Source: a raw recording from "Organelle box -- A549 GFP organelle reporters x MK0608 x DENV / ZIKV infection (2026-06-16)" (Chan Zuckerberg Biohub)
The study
Live A549 human lung adenocarcinoma cells carry one GFP organelle marker and one mCherry virus reporter per well. Wells are uninfected or infected with the virus matching the reporter, and receive DMSO (vehicle) or MK-0608, an inhibitor of viral genome replication.

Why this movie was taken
It is one of 16 TOMM20 fields from the Zika virus plus 30 uM MK-0608 condition, for comparison with infected DMSO and uninfected wells. Fields of one well may overlap and are not independent replicates. Top left: GFP-TOMM20 (mitochondrial outer membrane), maximum projection that may not span the cell depth. Top right: label-free phase, one plane. Bottom left: mCherry pAL17, a ZIKV translocation sensor; from general knowledge, not the record, such sensors sit in the endoplasmic reticulum and move to the nucleus once cut by viral protease. Bottom right: merge, GFP green, mCherry magenta. Four frames, at 0, 6, 12 and 18 h after the first; filming began a few hours after virus was added, dose not given. 0.353 µm per pixel; fluorescence at gamma 0.7, bright parts can saturate. No bleaching, drift or focus correction; cells can move, divide or detach unseen between frames.

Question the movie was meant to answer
In Zika-exposed cells given MK-0608, do the sensor's location, the mitochondria or the cells change over 18 h, and if so how?

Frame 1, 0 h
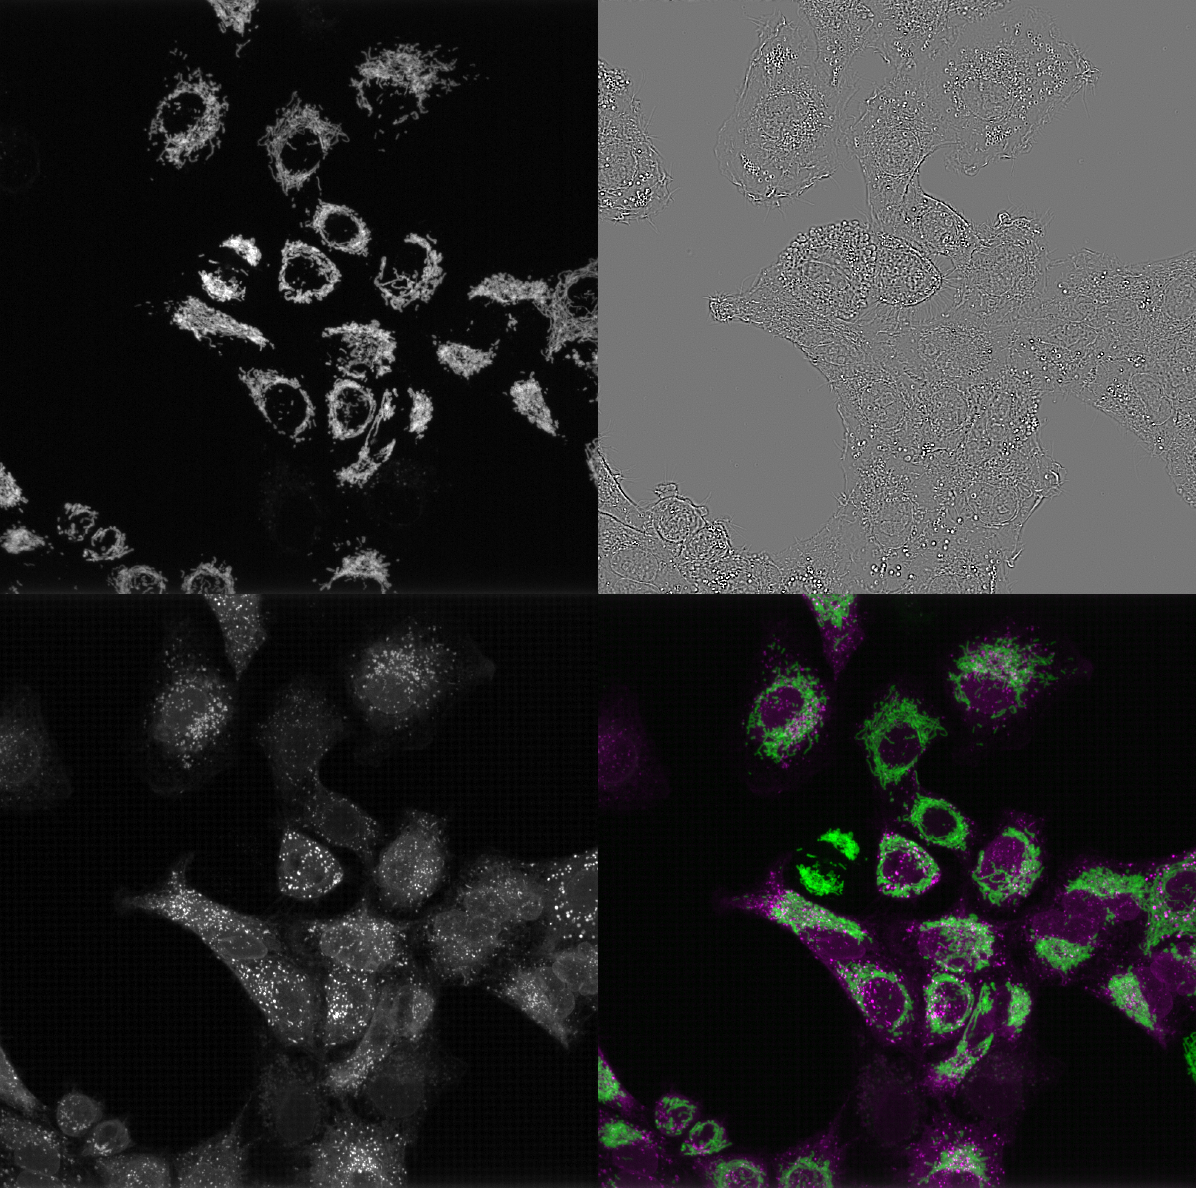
These A549 lung epithelial cells are a test of whether Zika virus can establish itself when its genome copying is blocked. Normally the incoming positive-strand RNA is translated at the endoplasmic reticulum into a polyprotein, which the viral NS2B-NS3 protease helps cut. New polymerase then copies the RNA, greatly amplifying protease production. MK-0608, a nucleoside analogue, should stop that copying but not the first round of translation. The pAL17 sensor should therefore stay mostly uncut, its mCherry outside the nucleus, if the drug holds.

At this early stage most cells are spread and attached in a loose island, and TOMM20 outlines threadlike mitochondria, mostly packed around or to one side of the nucleus. Two small, rounded neighbours at the edge of the lower sheet are probably fresh daughters, so the culture seems to be proliferating. Expression is uneven. At least three cells barely show TOMM20, and one large, granular cell, its mitochondria in two dense masses, lacks detectable sensor, so it cannot report infection.

The sensor is not cleanly cytoplasmic even now. Many cells carry bright puncta, probably lysosomal or aggregated mCherry, over a diffuse haze, and a fine rim outlines several nuclei, as expected for a protein in the endoplasmic reticulum and nuclear envelope. Several nuclei already match or slightly exceed their surroundings. Uninfected wells start with the same pattern, so this is the sensor's resting state, and only a later rise within a cell would suggest protease activity.

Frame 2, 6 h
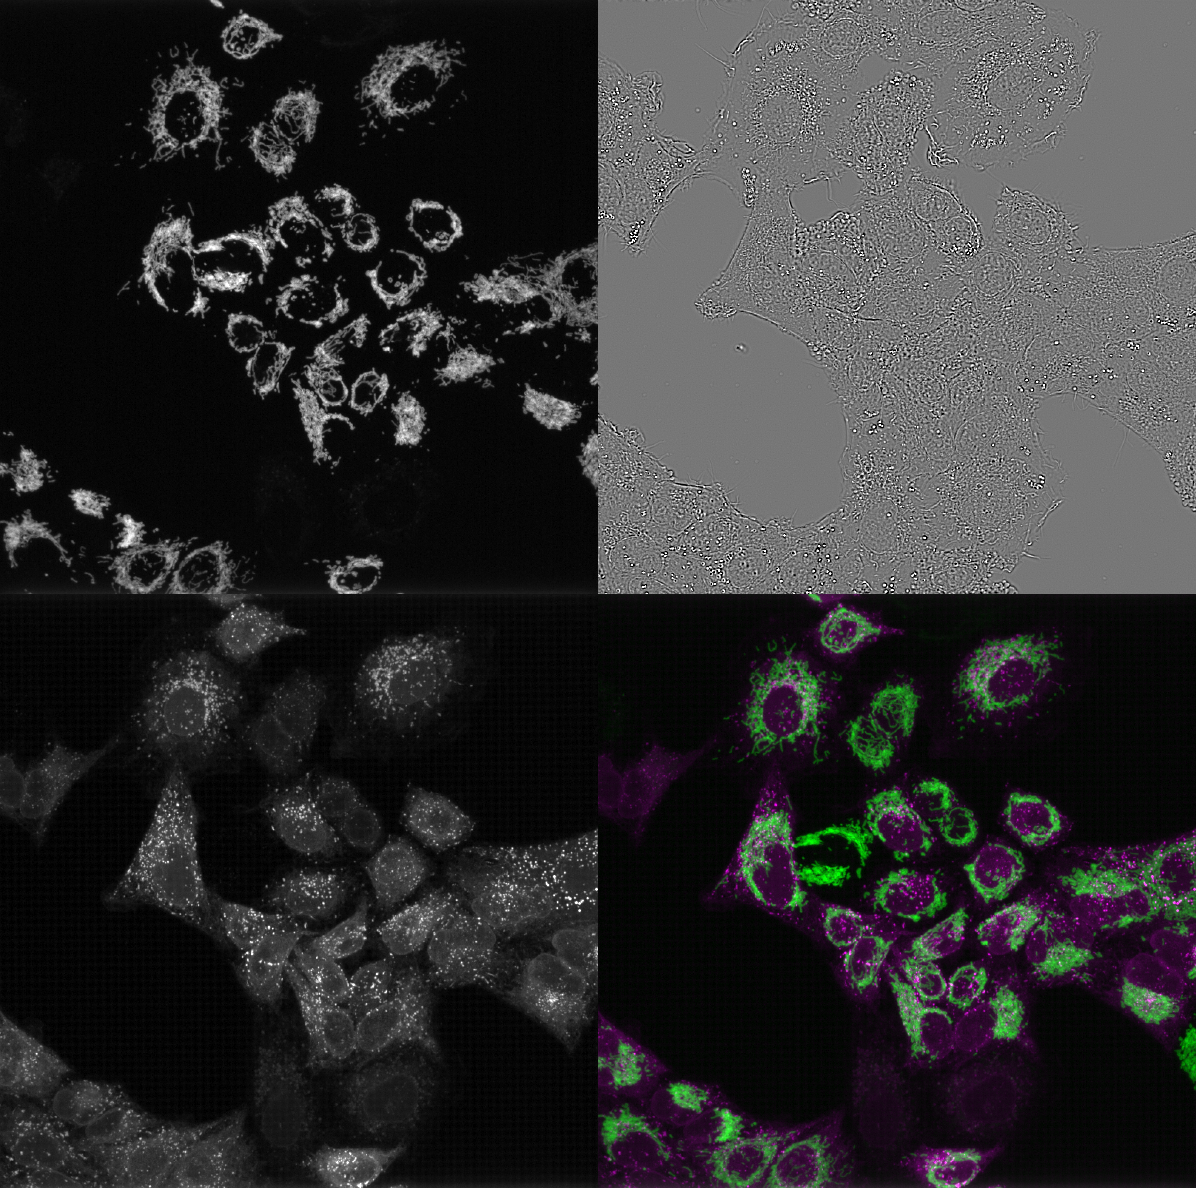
The population is still growing and rearranging, with no clear sign that Zika has gained ground. The middle of the island now holds more cells, several of them small, adjoining pairs with compact rings of mitochondria. These are probably recent daughters, although no mitosis was caught and migration could add to the crowding. Continued division would argue against strong toxicity from the drug or virus.

The sensor has not moved decisively into nuclei. Puncta persist over a diffuse haze, and the nuclei that match or slightly exceed their surroundings resemble those seen at the start. That fits protease activity staying below what the sensor can detect, as expected if MK-0608 blocks amplification, but cells that escaped infection, or an early time point, would look the same.

TOMM20 still marks mostly threadlike networks around nuclei; a few cells show short pieces or small rings, without general fragmentation. The granular, sensor-negative cell survives, its mitochondria now stretched along both sides of its nucleus.

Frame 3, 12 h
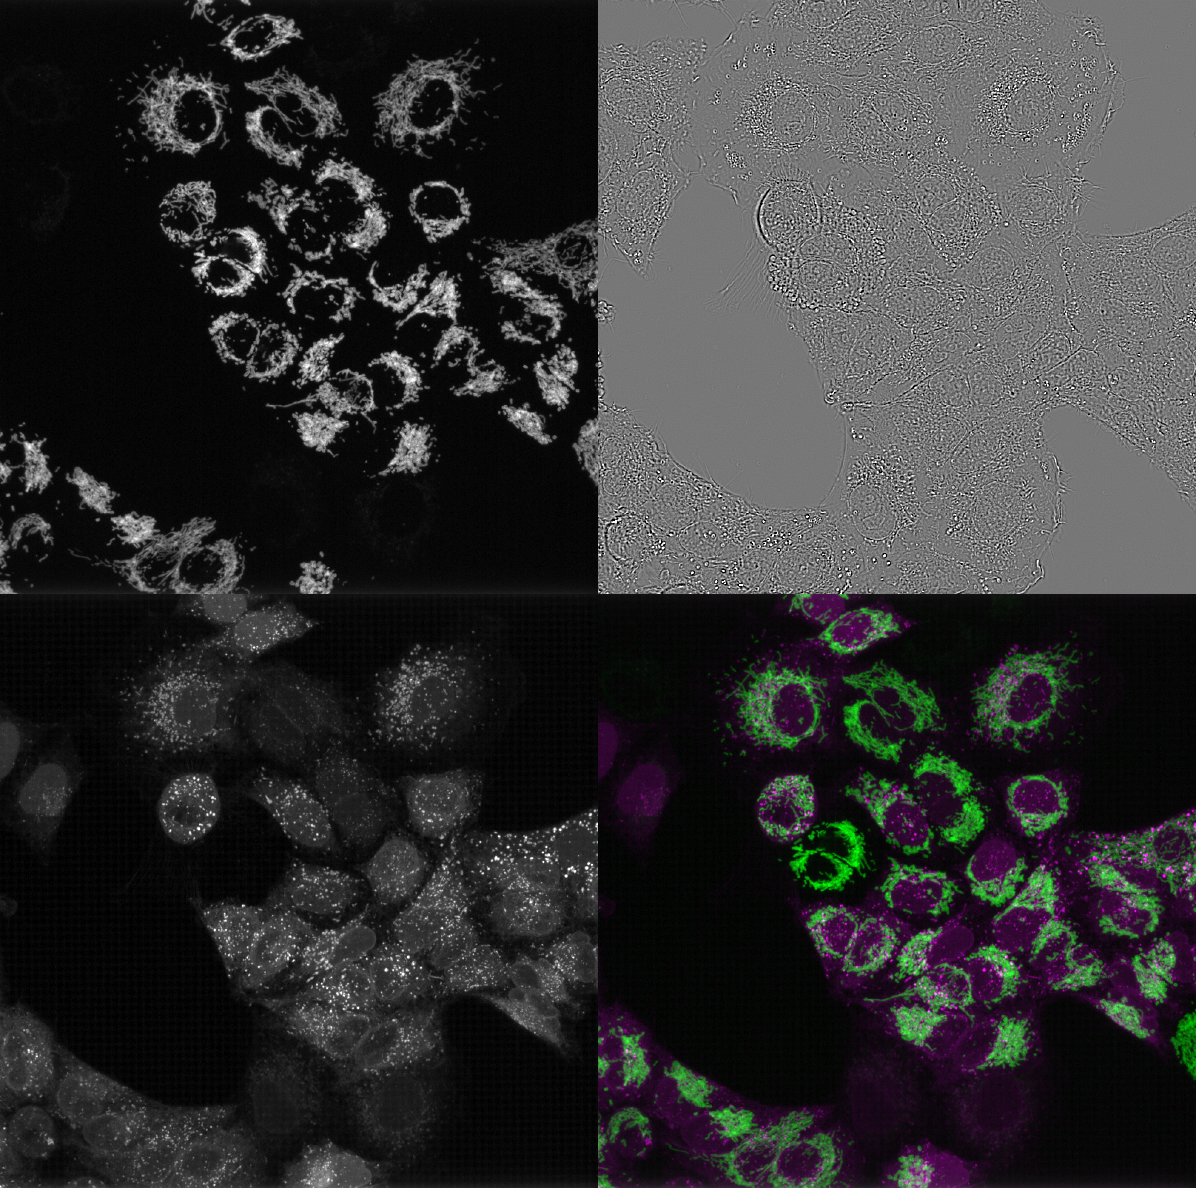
Most of the culture still shows no protease takeover, but a few cells are starting to convert. Two cells at the edge beside the island now hold more sensor in smooth, evenly filled nuclei than in the surrounding cytoplasm, and their nuclear signal is roughly double that of the pair there at 6 h. A cell cut off by the field's upper border looks similar. The cells have shifted, so the match to the earlier pair is uncertain. Uninfected wells, with or without the drug, show no such clear conversion at this time, so cleavage by viral protease is the likelier reading than basal leakage. Infected cells without the drug already have many bright, lobed nuclei, so MK-0608 is holding infection back here. Elsewhere puncta over haze persist.

The spread, triangular cell at the island's margin has probably rounded up, leaving fine retraction fibres on the substrate. TOMM20 remains threadlike in it, and its sensor puncta encircle a darker centre. Entry into mitosis is plausible, but early detachment would look similar. A second cell in the lower sheet is rounded too. The granular, sensor-negative cell's mitochondria now frame two hollows split by a seam. Phase contrast outlines a nucleus-like oval in each, suggesting division or a second nucleus.

Mitochondrial networks elsewhere are rearranged, not collapsed, giving no sign of widespread drug or viral toxicity.

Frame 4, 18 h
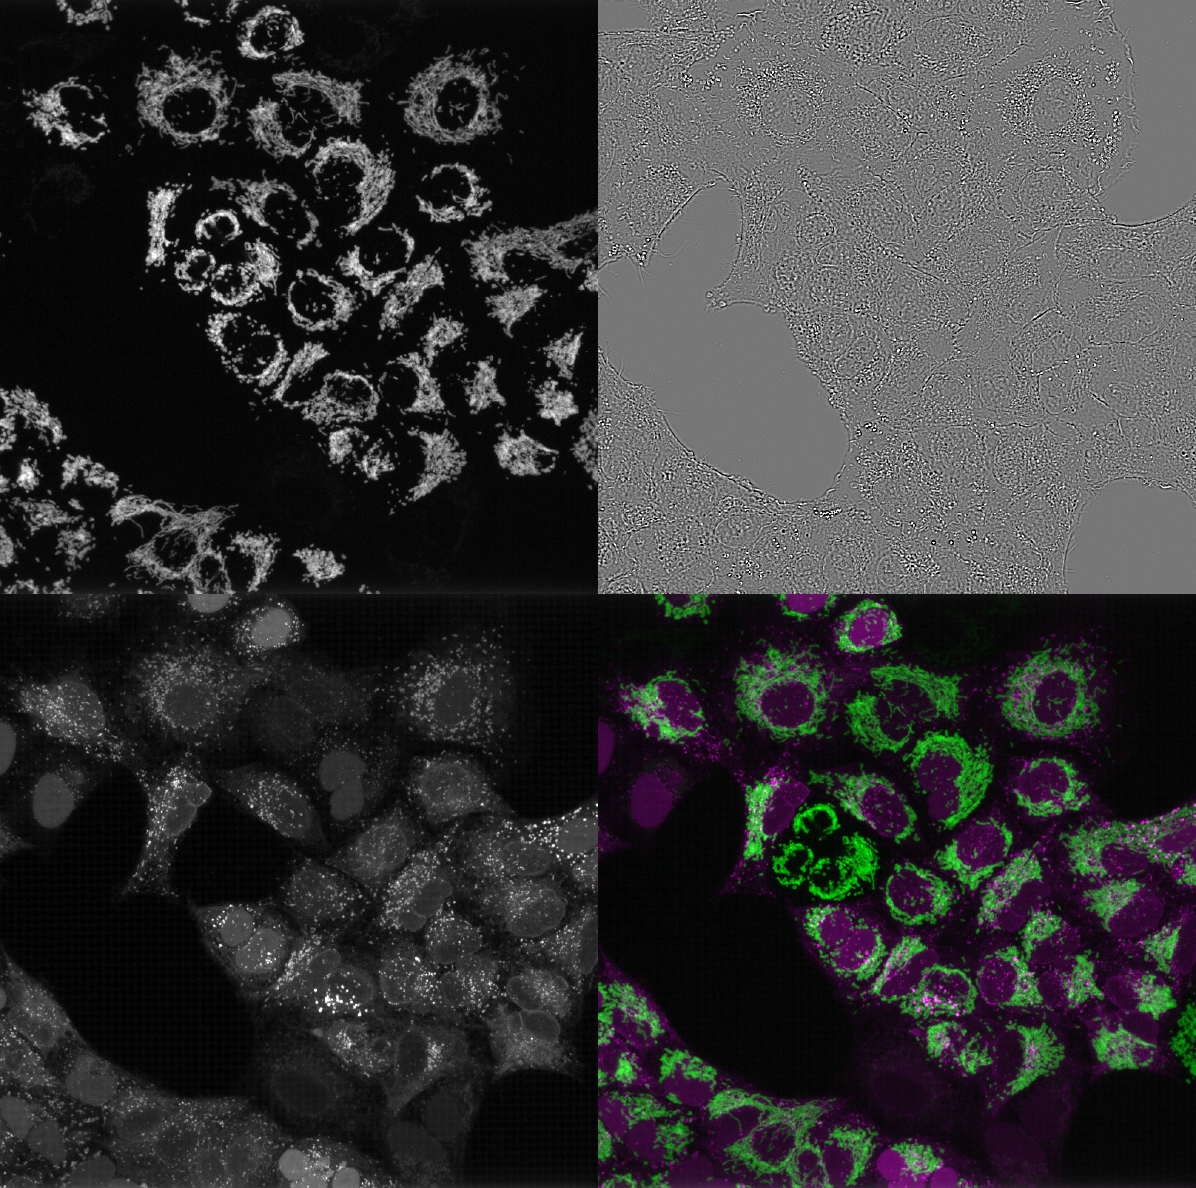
Nuclear sensor has now risen in a minority of cells, roughly a quarter of the sensor-bearing nuclei, which is good evidence of protease activity despite the drug. The two edge cells flagged at 12 h have nuclei about 1.5 times brighter than then. The cell with a crescent of mitochondria has gone from faint haze to a distinct two-lobed (or double) nuclear signal, nearly twice as strong. Paired nuclei at the island's margin, two cells at the upper border and several in the lower sheet have joined them. Uninfected wells show no comparable conversion, with or without the drug, so basal leakage is unlikely to explain it. A late rise fits slow replication escaping MK-0608 better than translation of incoming RNA, which should peak early. Most cells still show puncta over haze.

Mitochondria may be slightly shorter: more TOMM20 appears as rods and dots than at 6 h, though several cells, including one beyond the gap, keep long filaments. Uninfected wells reach about the same degree by now, so this need not be viral. Infected cells without the drug look more fragmented.

The rounded cell has apparently respread and now contains two adjoining nuclei, favouring mitosis over detachment, though whether two cells have separated is unclear. The granular, sensor-negative cell's mitochondria now ring three hollows. At least two coincide with rounded, nucleus-like outlines in phase contrast, so multiple nuclei or closely packed daughters are likelier than vacuoles. The sheet keeps spreading, with no widespread death.

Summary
Zika RNA entering these A549 cells should be translated into a polyprotein containing the NS2B-NS3 protease. MK-0608 should block the genome copying that amplifies it, leaving most pAL17 uncut. At 0 and 6 h, most sensor lay in puncta over a diffuse haze, with some nuclei already matching or slightly exceeding their surroundings, as in uninfected wells. By 12 h, two cells beside the island and one at the upper border had smooth nuclei brighter than their cytoplasm. By 18 h, such nuclei made up roughly a quarter of those bearing sensor, including the edge cells, a cell with a two-lobed or double nuclear signal, paired nuclei at the island's margin, and several at the upper border and in the lower sheet. Most cells kept the original pattern.

The culture meanwhile crowded and spread, from about 60% to over 80% of the field, probably partly by division: one margin cell apparently rounded at 12 h and by 18 h had respread with two adjoining nuclei. TOMM20 networks stayed mostly perinuclear and threadlike, with at most a slight shortening by 18 h. No widespread rounding or death was visible.

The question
The sensor did change location, in a minority of cells: a few at 12 h, about a quarter of nuclei at 18 h, with nuclear signal in the edge cells rising nearly threefold from 6 to 18 h. Mitochondria kept reorganizing, and any shortening was small and no greater than in uninfected wells. Cells kept spreading and crowding, and no widespread loss was seen.

Three uninfected fields, two of them with the drug, showed no comparable nuclear conversion, so basal leakage or the drug itself is an unlikely cause. An infected DMSO field had many converted, brighter, often lobed nuclei by 12 h, and visibly more broken mitochondria by 18 h. MK-0608 therefore appears to delay and weaken infection rather than abolish it. Another treated field of this well converted in many more cells by 18 h, so the extent varies between fields. In Vero cells the same compound at 11 µM nearly abolished Zika antigen, and viral RNA production began 10 to 12 h after infection [PMC4862633]. The late rise here fits incomplete inhibition, though some cleavage by protease from incoming RNA is not excluded. With one treated and one infected DMSO well compared, and 6 h gaps, the size of the delay is rough.

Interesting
1. Nuclear sensor rose in scattered cells, while close neighbours stayed unchanged. The edge cells barely show TOMM20, but the crescent cell shows it normally and other TOMM20-poor cells did not clearly convert, so low marker expression is not the rule. Cells may differ in viral dose, drug uptake or activation. The mosaic is clear at 18 h, its cause unknown. Staining for NS3 and double-stranded RNA in the same cells, plus a cleavage-resistant sensor, would test this.

2. The granular, sensor-negative cell's mitochondria went from two masses (0 h) to framing two hollows (12 h), then three (18 h). Phase contrast outlines a nucleus-like body in both hollows at 12 h and in at least two at 18 h, so I favour failed cytokinesis or closely packed daughters over vacuoles. DNA and membrane dyes with 10-minute imaging would decide.

3. At 18 h several cells, including one across the gap, kept long mitochondrial filaments while others had rods and dots. In Zika-infected neural stem cells, mitochondria fragment by 24 h [PMC7785723], and the infected DMSO field here points the same way. In this field overall shortening only matches uninfected wells, so cell-cycle stage, metabolic state or crowding could set the mix. Measuring mitochondrial length against nuclear sensor cell by cell across all wells, with a cell-cycle reporter, would test whether converted cells fragment first.

